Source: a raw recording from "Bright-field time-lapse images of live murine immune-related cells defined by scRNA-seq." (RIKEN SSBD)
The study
Single live mouse cells were filmed in bright field, then isolated by an automated cell picker and profiled by single-cell RNA sequencing, which gave each cell its type. One set covers three cell lines (T cell, leukemia, hematopoietic progenitor), another covers primary blood CD4+ T, CD8+ T and B cells.

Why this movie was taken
It is one of many recordings in a collection pairing live-cell images with sequencing-defined types; it was not chosen for any event. This cell was assigned to the T cell line; the three lines were apparently imaged as a mixture (inferred from the file name). Nikon Ti2-E, 20x objective, transmitted light, one focal plane, no fluorescent marker; grey level is optical contrast and depends on focus. 30 frames, 1 min apart, 0 to 29 min, none dropped or averaged. One panel, 32 x 32 µm, enlarged 4x (bicubic) to 0.08 µm per pixel from 0.32 µm, so fine detail is limited; contrast is fixed. The crop appears re-centred on the cell in each frame, so travel cannot be read. No treatment is recorded; medium, temperature and substrate are unknown.

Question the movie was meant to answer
What do the outline, size and internal bright-field texture of this cell look like, and do they change over 29 min?

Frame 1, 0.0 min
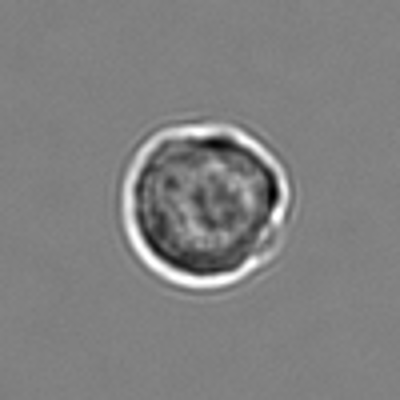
This is a single mouse T-lineage cell, identified by its later transcriptome and filmed alive without a label. It is about 12–13 µm across, larger than a resting blood T cell (typically 6–8 µm) and fitting a proliferating line, whose cells generally carry a large nucleus in a thin shell of cytoplasm. An actomyosin cortex under the membrane sets the outline: even tension rounds the cell, while local weakening or actin assembly lets the surface bulge, ruffle or extend. The recording asks how stable that outline, size and internal texture are over half an hour.

At the start the cell is rounded, with no uropod or leading lamella, so it is not polarized for crawling. The continuous refractile border and dense, mottled interior suggest an intact membrane. The mottling probably mixes chromatin, nucleoli and organelles, but no nuclear envelope can be traced with confidence.

The cortex is not uniform, however. One flank is smoothly curved, whereas the opposite side is angular and carries a small, pale protrusion a few micrometres wide where the border is interrupted. Its low contrast suggests organelle-poor cytoplasm, as in a bleb, though a thin ruffle or attached debris could look similar. Whether it retracts or moves within minutes should help distinguish these.

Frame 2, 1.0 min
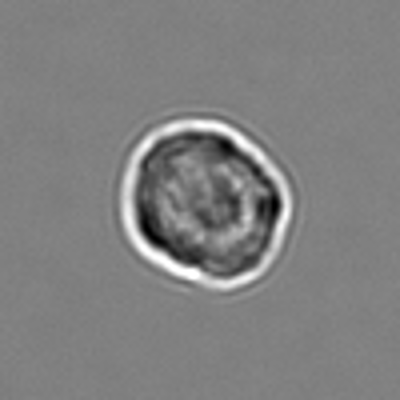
The cell reshapes its surface within a minute, so its cortex is active rather than a static shell. Two roughly opposite flanks flatten together, and the nearly round cell becomes an oval of about 14.4 by 12.8 µm at little-changed projected area, as if a band of actomyosin were squeezing it rather than letting it swell.

The pale protrusion is gone and the border there is now continuous. This weakens the debris reading and fits a bleb that was re-covered by actin and pulled in or absorbed, since blebs in other cells expand for 10–30 s and retract over 1–2 min (PMC4632591); a folding ruffle remains possible. At one end of a flattened flank lies a shallow notch, and beside it a broad, rounded lobe about 5 µm wide bulges out. Pressure probably pushes out this weaker stretch, or the old protrusion has spread along the surface.

The interior keeps much of its pattern, including a dark central cluster, perhaps nuclear, but appears turned by about 10°. A small roll therefore probably accompanies the squeeze, yet a turn alone cannot make a round cell oval. No stable front or rear has formed.

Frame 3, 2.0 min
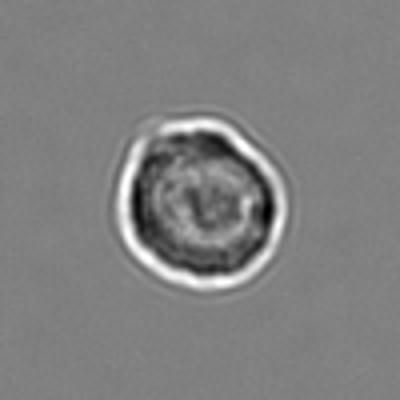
The cell has taken back one bulge and started another, so its cortex gives way at shifting sites rather than at one fixed front. The broad lobe and its notch have nearly smoothed out, as expected if contractile actomyosin re-formed under that membrane. On a side that was continuous a minute ago, the refractile border is now broken by a gap of about 1.5–2 µm, with a very faint, low-contrast cap just outside it. This resembles the first protrusion and probably is a new bleb, filled with cytosol pushed through a weak spot; a thin ruffle remains possible.

Whole-cell rolling looks less likely over this minute, because the dark patch beneath the slightly indented flank and the bright arc inside the opposite edge of the interior keep roughly their places. A paler, rounded central region with dark bars now stands out from a darker rim, perhaps nucleus and nucleoli within cytoplasm, though a small focus change could also reveal it. Overall size holds at about 13 µm, so the cell is neither swelling nor shrinking noticeably.

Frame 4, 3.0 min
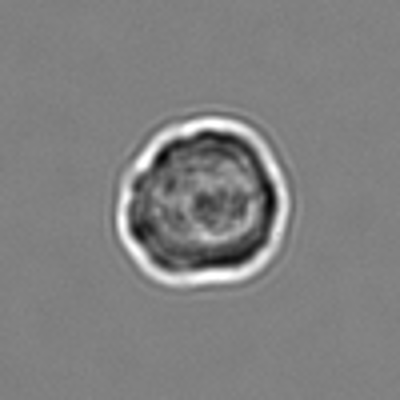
The cell has closed the gap within a minute and shifted its contraction to new stretches of cortex, continuing the cycle of local yielding and recovery. Where the border was broken it is now continuous and flattened, with a dark patch just beneath. This fits a small bleb retracted as actomyosin re-formed under its membrane, though a folded ruffle is still possible. Next to it, beyond a slight notch, a low lobe with a thinner border bulges out, perhaps the next weak spot or the old bulge spreading sideways. The far side has also flattened, while the formerly indented flank has rounded out.

That flank's dark patch faded as it rounded, so the patch probably reflects local surface curvature or cortex thickness, and was a poor landmark for judging rolling. Deeper features are better guides: the central dark cluster, a small dark spot beside it and the bright arc roughly keep their places, so the interior stays put while the surface remodels. Diameter remains about 13 µm, with no lasting front or rear.

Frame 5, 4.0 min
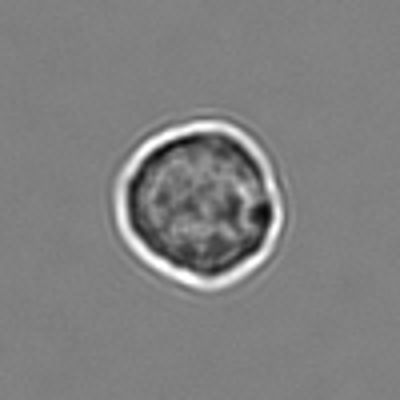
The cell has smoothed one side of its surface and put corners on the other, so the site of cortical remodelling has moved again. The flank that carried the notch and low lobe is now an even curve, as expected if actomyosin re-formed there and evened out the tension. The neighbouring shallowly indented stretch now comes to a blunt point between two straighter edges. On the side opposite the old notch, the border has thinned and flattened above a slight bulge, with a compact dark patch about 1.5 µm wide just inside it. That patch may be a local fold or a thickened, contracting cortex, though an organelle or vacuole near the membrane could look the same.

The interior changed too: the central dark cluster has broken into separate patches and the bright arc has lost its form. This weakens my earlier view that the interior stays put; cytoplasmic flow, partial rolling or a focus shift could each explain it. Diameter holds at 13–14 µm, arguing against marked swelling or shrinkage.

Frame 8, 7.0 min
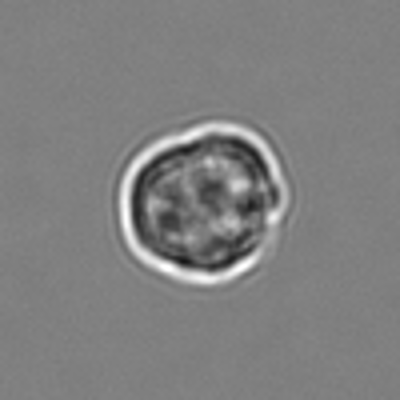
The cell keeps deforming, but one flank has now been unstable for about three minutes, so my picture of constantly shifting weak sites needs adjusting. The dark patch there stayed just inside the border from 4 to 6 min. At 5 min the border right beside it opened in a gap about 1.5 µm wide, and at 6 min it was continuous again. By 7 min a small bump about 2 µm wide protrudes at that place, next to a wider gap with a faint cap outside. This fits blebs pushed through a cortex that stays locally weak or repeatedly contracts and tears, although a ruffle could look similar.

The patch moved about 2 µm along the border between 4 and 6 min, and from 5 to 6 min the outline's brighter and dimmer stretches shifted with it by about 15°. The cell therefore probably turned a little, carrying the patch. Its persistence argues against a brief surface fold and favours a vacuole, an organelle or a lasting infolding. At 7 min it has been replaced by a dark spot in the bump and a weaker one deeper in; whether it split or moved is unclear.

The opposite flank drew out into a blunt point at 6 min and rounded again within a minute, while a flank between the point and the bump flattened strongly. No polarity was established, and diameter stays near 13 µm. The interior is now coarser and patchier.

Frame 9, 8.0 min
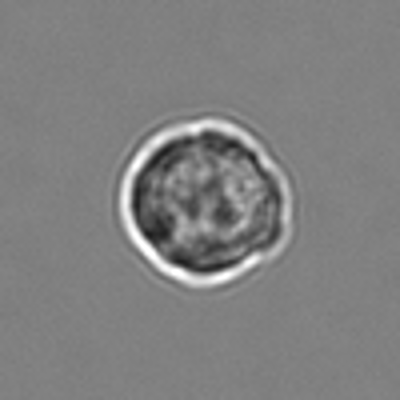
The cell has let its unstable flank yield over a wider stretch instead of pulling the bump back in. The small bump and the neighbouring gap have been replaced by one low lobe about 7 µm wide, with a thin, continuous border and a step where it meets the brighter border at each end. The bleb probably spread sideways as membrane detached from more of the weakened cortex, or two adjacent blebs merged; a broad ruffle could look similar. A faint line runs inside the lobe, roughly parallel to its edge. In blebbing cells, the old cortex can remain at the bleb base in this way, but an organelle boundary or optical fringe is also possible.

The dark spot in the bump is gone, so it was more likely part of that transient fold than a lasting vacuole. The interior looks finer-grained again, perhaps from focus or rolling. Elsewhere the outline is rounder, with only a small notch remaining, and diameter stays near 13 µm.

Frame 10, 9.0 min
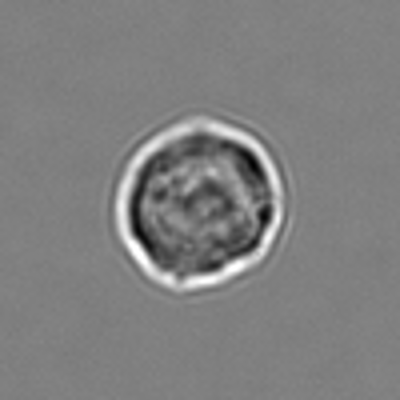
The cell has pulled in or absorbed the broad lobe within a minute, so even this wider stretch of yielding cortex could recover. The border there is now brighter and continuous and the flank is drawn closer to the cell body, as expected if actomyosin re-formed under the detached membrane and contracted. The faint inner line is no longer distinct. A compact dark patch a little over 1 µm wide now sits just inside the border, much like the one seen there from 4 to 6 min. Its return as the lobe disappears fits a recurring fold or crumpled cortex, although a vacuole coming back into focus remains possible.

Meanwhile the small notch elsewhere has given way to a blunt point with a paler border, and a sharper corner with a tiny nick has formed almost opposite. Contraction has therefore probably shifted again, without setting up a front and rear. A dark, arched cluster now occupies the cell centre, perhaps nucleolar or chromatin material, but rolling or focus could also explain it. Diameter stays at 13–14 µm.

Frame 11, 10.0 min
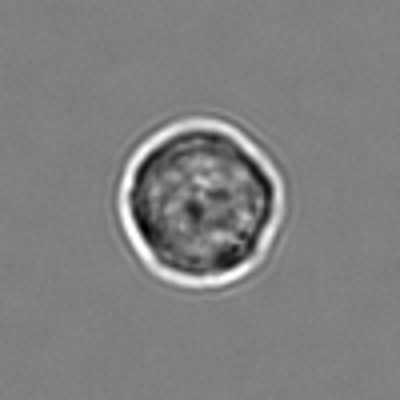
The cell has resealed its whole outline for now: the blunt pale point and the nicked corner opposite it have both been smoothed into even curves, and the border is continuous with no bleb or gap visible. A cortex with more even tension would look like this, probably because actomyosin has re-formed at the weak sites. Tension is still not uniform, as the stretch next to the unstable flank has flattened. The flank itself now forms a blunt corner with a shallow indentation beside it, probably from local contraction.

The dark patch beneath that flank is gone from its place. A larger dark cluster with two small spots lies further along the periphery, perhaps regrouped organelles or a new fold. The central arch has become two separate patches, so it was not a fixed nuclear landmark in this view. Simple rotation in the image plane does not match all these shifts; tilting, cytoplasmic flow or focus could contribute. Diameter remains 13–14 µm, without a lasting front or rear.

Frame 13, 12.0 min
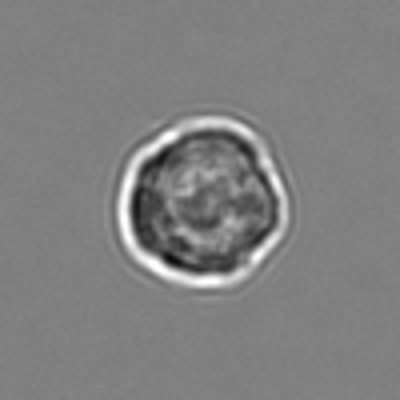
The cell held its even outline only briefly: cortical tension became uneven again within a minute, so the calm at 10 min was a pause rather than an end to remodelling. At 11 min the flattened stretch next to the unstable flank had become a low, pale-bordered lobe about 5 µm wide, ending in a notch, as expected if the cortex gave way there, though a ruffle could look similar. By 12 min the lobe has merged into a rounded shoulder. Three separate stretches are now flattened or indented, with blunt corners between them, probably because actomyosin is contracting at several sites at once without a common axis.

The peripheral dark cluster condensed at 11 min into a spot about 1.5 µm wide, set in from the border, then disappeared. This favours organelles or a vacuole leaving focus over a shallow surface fold. A pale-rimmed oval with dark bars, possibly the nucleus, also appeared at 11 min but is less distinct now; rolling or focus could explain both. Diameter remains 13–14 µm.

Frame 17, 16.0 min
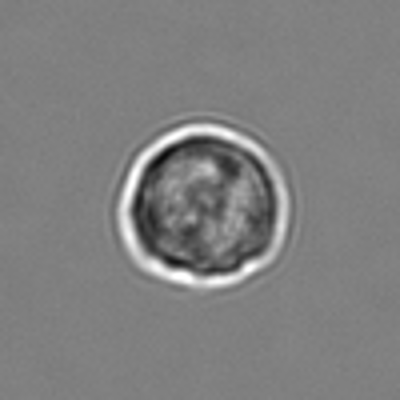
Over these four minutes the cell passes through several unstable outlines and then rounds up over most of its surface. It also turns bodily, so not every shape change is new contraction. The three-sided shape at 12 min draws out by 13 min into a blunt-shouldered oval of about 14.6 by 13 µm while the interior pattern stays in place, which is real squeezing.

From 13 to 14 min the interior pattern, including a pale oval that may be the nucleus, turns by about 18°, and the brightness pattern of the border goes with it. The long axis turns in the same sense by a similar amount. The cell has therefore probably rolled in the image plane, carrying its shape along. Meanwhile several shallow indentations appear around it, and at 15 min it is angular, with a pale-bordered point.

By 16 min the point is gone, and the only obvious unevenness is a low lobe about 5 µm wide between two notches. Membrane may be yielding between two contracting stretches, though a ruffle could look similar. One notch lies near where the border has been flattened or indented since 12 min, so that site may be long-lived. The pale oval loses definition after 14 min and dark patches appear elsewhere inside; tilting or organelle movement could explain this. No lasting polarity has formed.

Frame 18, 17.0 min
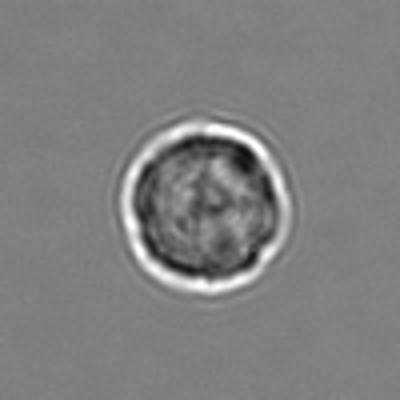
The cell has evened out one side of the low lobe, while the notch on its other side now marks the edge of a different bulge. Where the lobe stood at 16 min the outline is again a nearly even curve with only a tiny nick, probably because actomyosin re-formed there and drew the surface together. Across the remaining notch, the neighbouring flank now forms a low bulge about 5 µm long with a thinner border. A lasting contractile site could be letting membrane yield first on one side and then on the other, though a ruffle could look similar.

The dark patch set in from the border at 16 min is replaced by a darker one, nearly 2 µm wide, directly beneath the border. This may be the same organelle cluster or vacuole moved outward, or a new cortical fold. It and the notch shifted in opposite senses around the cell, so simple in-plane rotation cannot explain both. Diameter stays near 13–14 µm, without a stable front.

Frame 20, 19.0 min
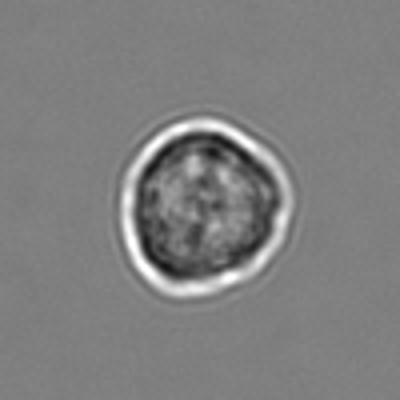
The cell has spread its flattening from a single notch to long stretches of surface, squeezing the low bulge into a corner rather than absorbing it. At 18 min the notch opens into a straight edge and the outline becomes many-sided, as if several cortical stretches were contracting together. By 19 min most of these corners have smoothed out, but the flanks on either side of the bulge are straighter and meet at its pale, blunt tip, with a new small dent beside it. Tension in those flanks probably pushes cytoplasm toward a weaker stretch between them, though a ruffle seen edge-on remains possible.

The interior appears to turn by about 30° between 18 and 19 min. The dark patch that loosened under the neighbouring flank at 18 min is matched at 19 min by a smaller spot about 35° further round and slightly deeper. A roll of the cell contents carries the patch there more simply than dispersal would, although it also fades. The corner did not go round with them, so it probably belongs to surface mechanics and is not a marked piece of membrane. The notch was therefore not a fixed contractile point, as I suggested.

Diameter holds at 13–14 µm, and two minutes of persistence do not make the corner a leading edge.

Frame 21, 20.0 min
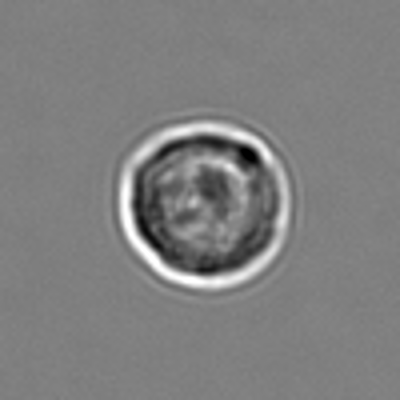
The cell has rounded up within a minute, absorbing the pale corner and its dent into an even curve. Cortical tension therefore probably evened out there, so the corner was a passing bulge and not a leading edge. The border on that side is still thin, and a blunt corner and a shallow indentation remain on the opposite side, so contraction has not become fully uniform. The outline is now nearly circular, at 13.5–14 µm and only slightly smaller than before, which rounding or a small tilt could explain without volume loss.

The cell contents have also turned back by roughly 30–40°, opposite to the turn of the minute before, so the cell probably rocks in place instead of rolling steadily. A very dark patch, about 1.5 µm wide, now sits under the formerly straight flank, where the border bows out slightly. It lies where this turn would carry the smaller spot from 19 min, though it is darker and closer to the border. That favours a vacuole or organelle cluster moving with the cell over a new fold. Deeper in, a bright arc bounds a pale region with dark patches, possibly nucleus and nucleoli.

Faint lines now follow the border on several sides, weakening my suggestion at 8 min of old cortex at a bleb base and favouring optical fringes.

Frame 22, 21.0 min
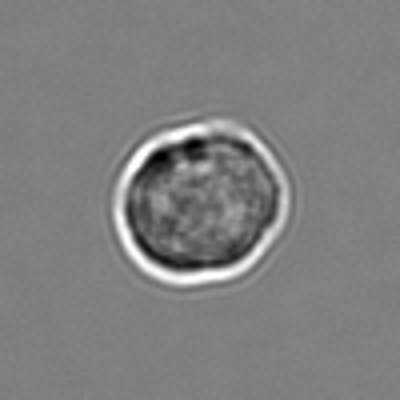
The cell lost its rounded shape within a minute, so the even tension at 20 min was another pause. Contraction probably resumed unevenly: several stretches are flattened or slightly dented, with blunt corners between them. Beside one flattened flank, the border fades over a low bulge about 3 µm wide. Cytoplasm may be pushing through a weakened cortex there, as in an early bleb, although a thin ruffle could look similar.

The single dark patch is gone from its site. Two patches, each about 1.5 µm wide, now lie under the flattened flank, one beside a dent and next to the bulge. This pairing fits cortical folds near contracting sites, but moved or split organelle clusters remain possible. The patch and the opposite indentation may both have shifted the same way around the cell, so some rolling is plausible. The inner arc and pale region have given way to finer mottling, which in-plane rotation alone cannot explain; tilting or focus could. At about 14 by 13 µm, the cell shows no sign of shrinkage.

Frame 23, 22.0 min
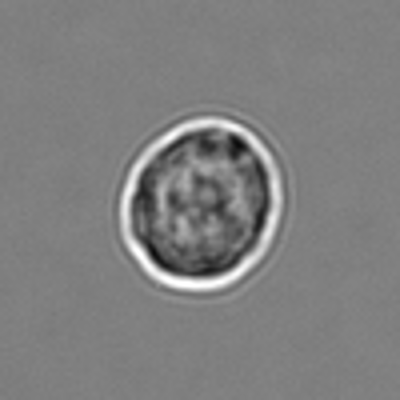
The cell draws in its weak stretch and is squeezed along a new direction. The pale bulge has gone and the border is continuous, as expected if actomyosin re-formed there. The outline is a clearer oval, about 14.2 by 12.6 µm, with its long axis turned by about 40°; the flattened flanks shifted the same way, so contraction has probably moved round the cortex or the surface has rolled.

The contents do not follow this as a solid body. Two dark patches still lie 2–3 µm apart, but if they are the pair seen a minute ago, they sit 40–50° round in the opposite sense to the long axis. The rest of the interior pattern does not carry over at any in-plane turn. One in-plane roll of the whole cell therefore cannot explain this minute; tilting toward or away from the focal plane, movement of the contents relative to the surface, or newly visible patches are all possible.

The patches no longer lie by a dent, and one is set in from the border. This weakens my suggestion that they are folds at contracting sites and favours organelle clusters or vacuoles, though the matching is tentative. A low bulge with a thinner border lies beside the sharper notch, probably from uneven cortical tension. Dark patches around a pale centre also appear, perhaps chromatin or nucleoli. There is no sign of swelling or marked shrinkage.

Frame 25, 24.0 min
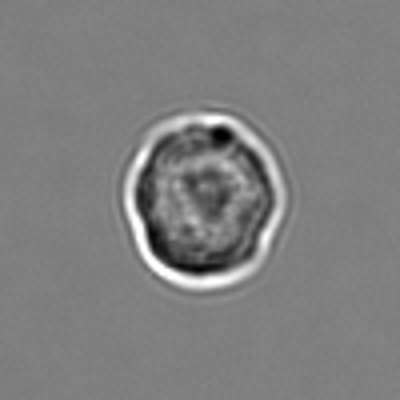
The cell is squeezed between two roughly opposite flanks into its most elongated shape so far, and it opens and closes another small break in its cortical outline. At 23 min it measures about 14.9 by 12.7 µm. Where one of the pinched flanks yields, a gap about 2 µm wide with a faint cap outside interrupts a border that was continuous a minute earlier, which fits pressure from the squeeze forcing out a bleb. By 24 min it is sealed, as expected if actomyosin re-formed beneath it, and the cell has shortened to about 14.4 µm; a brief ruffle is possible. Beside this site, a low lobe about 5 µm long now has a paler border, where the bleb may have spread or a neighbouring stretch yielded.

The indentations on the two flanks persist, and one deepens, so contraction probably lasts longer there. The interior hardly turns up to 23 min, then probably by 10–20° by 24 min, in the same sense as the long axis.

The two dark patches give way to one loose patch, then a compact, very dark one nearly 2 µm wide under the border. Merging organelles or vacuoles could do this, as could a fold or a tilt. Dark patches around a paler centre reappear inside, possibly nuclear. Projected area changes by only a few per cent, so the cell is deformed and not enlarged.

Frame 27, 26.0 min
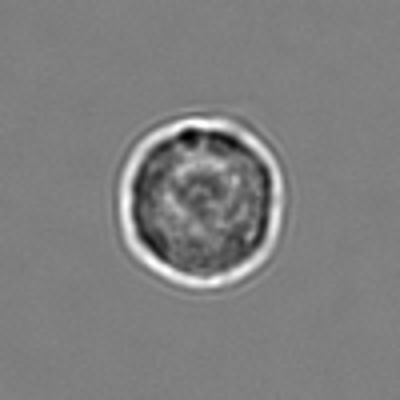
The cell passes through a sharply uneven contraction and then relaxes into a nearly even outline. At 25 min the two opposite indentations open into long, straight flanks, while a dent deepens next to a blunt point and a pale lobe about 4 µm wide bulges beyond a notch. Contracting cortex probably drove cytoplasm into weaker stretches, although the lobe could be a ruffle. By 26 min the lobe and dent are gone and the border is continuous, as expected if actomyosin re-formed and evened out the tension. A few flattened edges remain, so the contractile sites noted at 24 min broadened and weakened rather than staying fixed.

The compact dark patch survives both changes of shape, which favours a vacuole or organelle cluster over a brief fold. It ends about 2 µm further along the border, but the interior pattern turns with it by about 22° between 25 and 26 min. The cell has therefore probably rolled in the image plane, and the patch was carried around instead of travelling on its own. A central dark cluster within a paler surround also persists and turns with the rest; it becomes fainter, possibly nuclear material tilting slightly out of the focal plane. Diameter stays at 13–14 µm.

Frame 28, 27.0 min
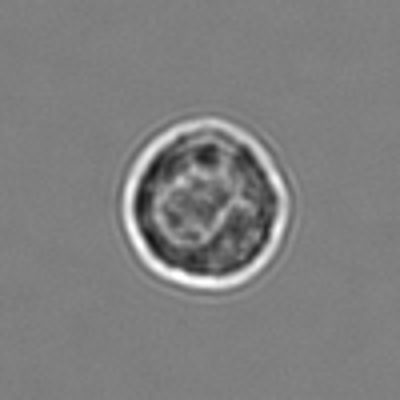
The cell has shifted its interior relative to the focal plane, bringing a sharply bounded compartment into view. A thin pale line now encloses most of an oval about 6–7 µm across, with dark patches of about 1 µm inside. This is the best candidate so far for the nucleus, with nucleoli or dense chromatin. It sits off-centre and has one nearly straight side, and it is small for the nucleus of a proliferating lymphoid cell of this size. An off-centre section through an indented nucleus could explain that, though a large vacuole or folded membranes are not excluded. It may be the cluster and pale surround of 26 min, tilted; the cell border is as sharp as a minute ago, so the whole cell has not obviously gone in or out of focus.

The compact dark patch has moved about 1.5 µm, mostly inward, and now lies clear of the border. This strengthens the vacuole or organelle reading over a cortical fold, although tilting could contribute.

At the surface, one flank has straightened and ends in a blunt corner with a dimmer border, while the opposite side has rounded. Cortical tension is therefore probably uneven again. No gap or distinct bleb is visible, and diameter stays at 13–14 µm.

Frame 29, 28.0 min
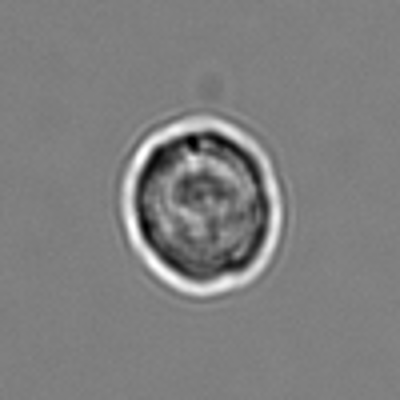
The cell is squeezed between two opposite flanks and draws out along one axis, to about 14.4 by 12.7 µm, as contraction probably shifts to new stretches of cortex. The blunt, dim-bordered corner has flattened into one long side, and the side opposite has flattened too. A shallow notch has formed in a previously rounded flank, with a small dark indentation beneath it, fitting local actomyosin pulling. The border remains continuous, with no distinct bleb.

The sharply bounded oval is no longer traceable; only a central dark cluster with a paler surround remains. A nucleus would not be expected to vanish in a minute, so if the oval was nuclear, it has probably tilted out of the plane in which its edge was sharp. The border keeps nearly the same width and brightness, so refocusing of the whole cell is not evident and the elongation is probably real. Concentric lines inside the rim are more likely optical fringes than structures.

The compact dark patch, now narrower and very dark, again touches the border, 1–1.5 µm from its last position. A mobile vacuole or organelle cluster still fits, but the shallow dent beside it makes a cortical fold plausible again, weakening my 27 min preference.

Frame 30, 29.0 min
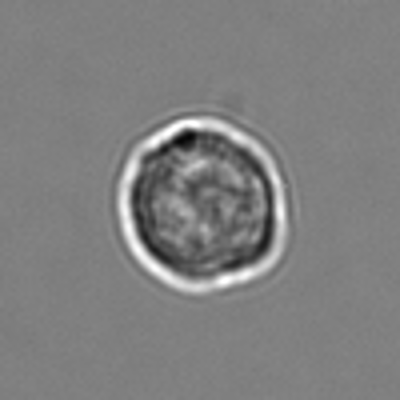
The cell has given up its slight elongation and become angular again, about 14 by 13.5 µm, so the long axis at 28 min was a passing deformation and not the start of polarity. The flank beside the dark patch has straightened, with a shallow dent at its far end. Opposite it, the small notch has opened into a flattened stretch next to a blunt corner with a paler border. Contracting cortex is probably spreading along these flanks and pushing cytoplasm into the corner, though no gap or distinct bleb is visible.

The dark patch has broadened from about 1 to 2 µm along the border. This fits a fold beneath the straightened flank, or a vacuole or organelle cluster pressed against it. The interior keeps part of its arrangement with at most a few degrees of turning, including a pale arc beneath the patch, so the surface changed while the contents stayed roughly in place. The central cluster has nevertheless broken up into finer mottling, and the nucleus remains unconfirmed.

Over 29 min, then, the outline changes every minute or so while size stays nearly constant, and the texture sometimes carries over and sometimes does not. The cell appears intact and mechanically active, without a lasting front or rear.

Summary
This T-lineage cell stays rounded and unpolarized while its surface remodels continually. Actomyosin under the membrane probably contracts unevenly: some stretches flatten or dent, pressure pushes cytoplasm through weaker ones, and re-formed cortex draws them back. Bleb-like gaps or bumps appear at 0, 2, 5, 7 and 23 min. All but the 7 min bump close within about a minute; that one spreads into a broad lobe by 8 min and is recovered by 9 min. Thin ruffles could look similar.

The cell is briefly squeezed into an oval at 1, 13, 22–24 and 28 min, most strongly at 23 min (about 14.9 by 12.7 µm), and is angular or nearly even in between (most even at 10–11, 16, 20 and 26–27 min). None of these shapes becomes a lasting front or rear. The contents also turn in the image plane: about 18° by 14 min, about 30° by 19 min and roughly as far back by 20 min, and about 22° by 26 min. The cell therefore rocks in place, and some apparent movements of dark patches are this turning. Diameter stays near 13–14 µm, with no sign of lysis or sustained shrinkage.

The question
The movie answers this partly. Outline and size are clear: the cell is near-circular, about 13–14 µm across, with a refractile border that is briefly interrupted. The outline changes from minute to minute, from a pale protrusion at 0 min to a bump and gap at 7 min, a low lobe between notches at 16 min, an oval at 23 min and an angular shape at 29 min. Size shows no sustained trend, although one plane cannot measure volume.

The texture is mottled, with dark patches and paler areas. It changes intermittently: the pattern is partly carried over in some minutes (1–2, 12–14, 24–26 and 28–29 min), sometimes turned, and is unrecognizable from one frame to the next in others (3–4, 20–22 and 26–28 min). An oval, possibly the nucleus, is sharp only at 27 min. The border keeps nearly the same sharpness throughout, so large focus changes are not evident, but tilting and real rearrangement of the contents cannot be separated in one plane.

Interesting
1. The cell makes bleb-like protrusions yet keeps its size and recovers its outline. This could be non-apoptotic cortical instability, normal for the line or caused by handling or weak adhesion; T cells with lowered Arp2/3 also round up and bleb (PMC7028084). Two other cells of this line in the collection elongate or lobe more strongly, so this one is at the calm end of those three. I am confident of the remodelling and moderately confident of blebbing. Image labelled F-actin and membrane every few seconds, with an apoptosis marker and mild myosin II inhibition.

2. A compact dark patch recurs near the border, and one is probably followable from 24 to 29 min. It is carried around with the turning interior at 26 min, then moves inward at 27 min and back by 28 min. It could be a vacuole, an organelle cluster or a cortical fold; moving with the interior favours the first two, but my confidence in its identity is low. Fast z-stacks with membrane, lysosome and mitochondrial dyes would separate these.

3. Contraction sometimes favours roughly opposite flanks, as at 1, 22–25 and 28 min, without establishing polarity. The cell may lack an adhesive or chemokine cue to stabilize an axis. I am moderately sure of the pattern, but not of the cause, nor of whether the rocking is driven by the cortex or by fluid motion. Test with myosin reporters on ICAM-1, with and without a chemokine whose receptor the line expresses, and with beads nearby to report flow.

